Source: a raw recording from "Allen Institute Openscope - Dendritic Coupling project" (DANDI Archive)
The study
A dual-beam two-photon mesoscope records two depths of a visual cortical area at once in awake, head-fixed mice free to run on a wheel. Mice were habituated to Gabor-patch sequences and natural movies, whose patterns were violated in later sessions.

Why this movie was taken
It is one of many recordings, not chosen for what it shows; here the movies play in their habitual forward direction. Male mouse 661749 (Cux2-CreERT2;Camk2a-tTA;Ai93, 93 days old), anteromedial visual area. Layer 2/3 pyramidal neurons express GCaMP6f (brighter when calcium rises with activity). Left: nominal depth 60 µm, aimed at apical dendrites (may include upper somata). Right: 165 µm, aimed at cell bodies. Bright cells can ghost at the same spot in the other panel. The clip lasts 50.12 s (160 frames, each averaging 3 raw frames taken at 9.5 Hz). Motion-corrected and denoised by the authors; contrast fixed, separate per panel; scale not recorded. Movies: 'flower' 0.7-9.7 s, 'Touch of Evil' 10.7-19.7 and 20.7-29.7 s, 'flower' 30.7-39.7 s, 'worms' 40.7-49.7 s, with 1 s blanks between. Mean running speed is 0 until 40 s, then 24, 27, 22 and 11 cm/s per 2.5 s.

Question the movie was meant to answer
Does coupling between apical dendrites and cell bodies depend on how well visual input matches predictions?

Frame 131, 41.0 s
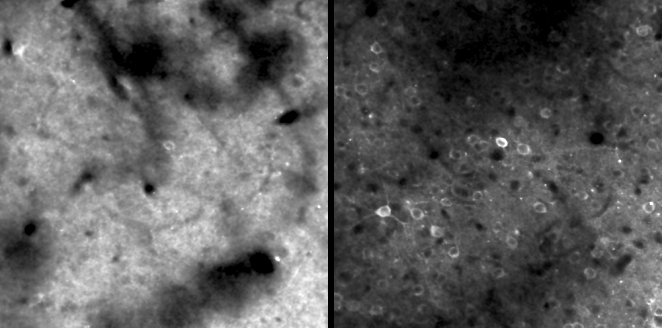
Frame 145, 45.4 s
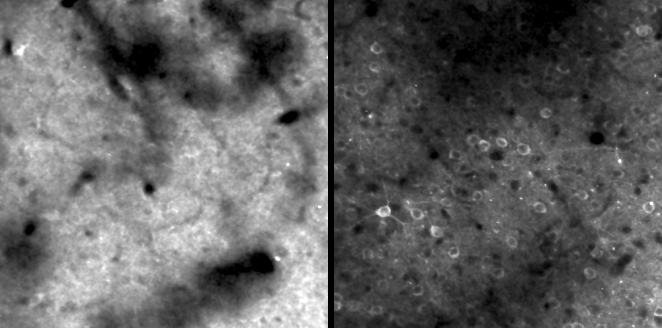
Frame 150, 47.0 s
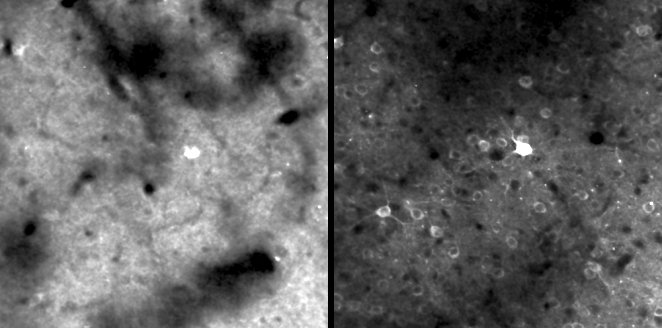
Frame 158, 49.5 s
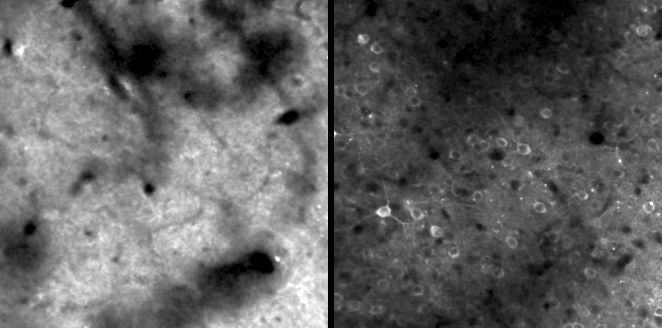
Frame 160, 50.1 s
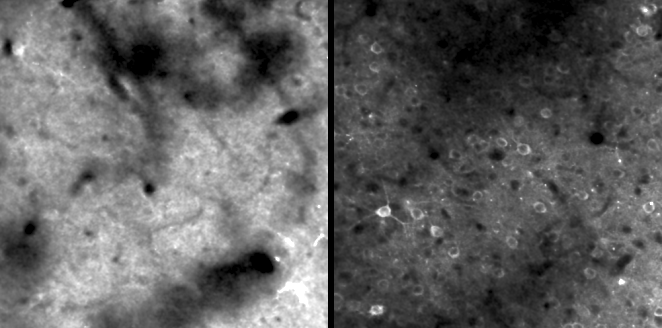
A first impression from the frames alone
Branched apical process and a compact deep spot rise together just after a movie ends. Seen: several shallow branches and a broad junction hardly change at 49.5 s, rise at 49.8 s and brighten together at 50.1 s; a compact deep spot almost beneath rises in step. Inference: the branch shape and the mismatch in brightness and form argue against a ghost, so this may be one neuron's tuft and its trunk in cross-section, the only plausible two-depth pairing of this kind in the clip. No soma lights up there, so direction is unknown. The event is still rising at the end. The mouse is slowing, so a depth shift exposing a normally out-of-focus bright process is a real alternative, though fine structures elsewhere do not show a matching change.

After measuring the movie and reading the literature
Surface branches flash with a spot below them
Branches near the brain surface brighten together with a small spot about 100 micrometres below them, and the same spot brightened together with one of those three surface sites eight days earlier, so they may be the crown and stalk of one nerve cell, although this rests on one event per day.

Pyramidal neurons send an apical dendrite up to a branching tuft near the surface. This recording asks how tuft and cell body are coupled, but with dense labelling it is rarely possible to say which shallow branch belongs to which deep structure. The first reader proposed one such pairing.

What would settle it, a volume stack, the raw frames after the cut and the whole session, is not available here. What can be said rests on two events.

The event in this clip is real. In the last two frames a junction and two further branch pieces brighten in the shallow plane, each its largest local rise of 146 frames, while a compact deep spot about 8 pixels from the junction centroid rises to 29 times baseline scatter. Two branch pieces and one junction arm have no deep counterpart, so they are not ghosts; some of the junction over the spot may be. No focus or position step occurs. The apparent slow start from frame 150 should be discounted: isolated events in all six movies show the same plateau about 30 raw frames early, which points to the denoiser. Averaging three raw frames hides the order, and the cut hides the decay.

The best available test was another day. The same field was imaged eight days earlier. A deep spot at the same place, to within a few pixels, fires once in that clip. In that frame the shallow plane shows the expected ghost plus a brighter peak seven pixels aside, inside the junction, and the largest excess over a generous ghost model among 26 events. The mouse was not running. So spot and junction coincide in 2 of 2 spot events.

The rest of the tuft did not follow. The upper branch did not repeat. A fragment beside the right branch brightened, but the branch outline itself ranked 12th of 146 frames, and local registration moves the fragment further from it. Right-branch and fragment signals also appear at other frames without the spot. A changed shallow focus, local branch activity or a second cell could explain this.

I infer, at about 60%, one neuron: tuft at 60 um, trunk at 165 um, soma deeper. Separate cells active together, or the cap of a soma below the plane, remain open. 'Just after a movie ends' is not supported: four of four earlier blanks are silent, and the earlier-day event begins before its movie ends. A different deep cell does fire near all five movie ends.

Tuft-wide events coincident with trunk activity are established in layer 5 (PMC6974354), and similar activity across branches of one layer 2/3 cell in PMC9233502. This is a candidate new example, useful mainly as a place to look in the full recordings.

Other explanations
1. Two or more cells active together (about 22%). For: other deep cells also rise at the end of the main clip (upper right, lower left), the 85-day deep difference map shows other structures too, and two of three branches did not clearly repeat. Against: spot and junction are silent otherwise, and coincide in 2 of 2 spot events.

2. The spot is the cap of a soma just below the deep plane (about 12%; still one neuron). For: it is over half a soma's width. Against: compact, never ring-shaped. Needs a stack.

3. Ghost between planes. Excluded for the upper branch, right branch and lower-left arm in the main clip. It contributes to the junction over the spot and to the in-place peak at 85 days.

4. Focus or depth shift as the mouse slows (about 3%). Against: no step in shift or correlation, few structures change, and the spot-junction repeat came in a stationary mouse. The depth change itself was not measured.

5. Denoiser, averaging or excerpting (about 2% for the event). The denoiser explains the slow pre-rise and perhaps the dip at the spot. Averaging three raw frames hides order. The clip is cut mid-session (raw frames 34356-34835 of 37455), so the last frame is no recording edge, but the cut removes peak and decay.

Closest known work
NEAREST: PMC6974354 (opened at keyword passages). Layer 5 V1 neurons, semi-simultaneous soma, trunk and tuft imaging; tuft events widespread (sibling branches r=0.92) and highly coupled to trunk. Same: multi-branch tuft events coincident with trunk. Different: layer 5, sparse labelling with reconstruction, V1. Left as new here: only a candidate pair in densely labelled layer 2/3 of AM, with 2 events and inferred identity.

PMC9233502 (opened): layer 2/3 tuft branches traced to one soma usually have similar activity, occasionally local to one branch, which would fit the partial repeat. Different: anaesthetised auditory cortex, reconstructed cells.

PMC7001879 (opened): tuft-wide events in layer 1, and Cux2 layer 2/3 apicals and somata in paired sessions. Different: planes not simultaneous, barrel cortex.

PMC10860604 (opened): responses in somata and apical dendrites of different cells; cites mixed earlier coupling results.

PMC10192216 (opened): notes vertically traversing dendrites and several segments of one neuron among dendritic ROIs.

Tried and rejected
Movie-end response: rejected, 4 of 4 earlier blanks silent and the 85-day event starts before the movie ends. Gradual rise from frame 150 as biology: rejected as probable denoiser leakage. Repeat of the right branch, claimed in my first draft: withdrawn after checks. Statement that no branch-only event occurs in the two clips: withdrawn (frames 112-113 and 125 of the 85-day clip). Repeat of the upper branch: not found. Generic pairing count in six movies: near or above a time-shift null, no more than the null maximum in three, but the rule keeps ghosts and discards the event under study, so not used. 120-day movie: registers but spot silent. Literature search for the denoising method found nothing usable, so its name is not claimed.

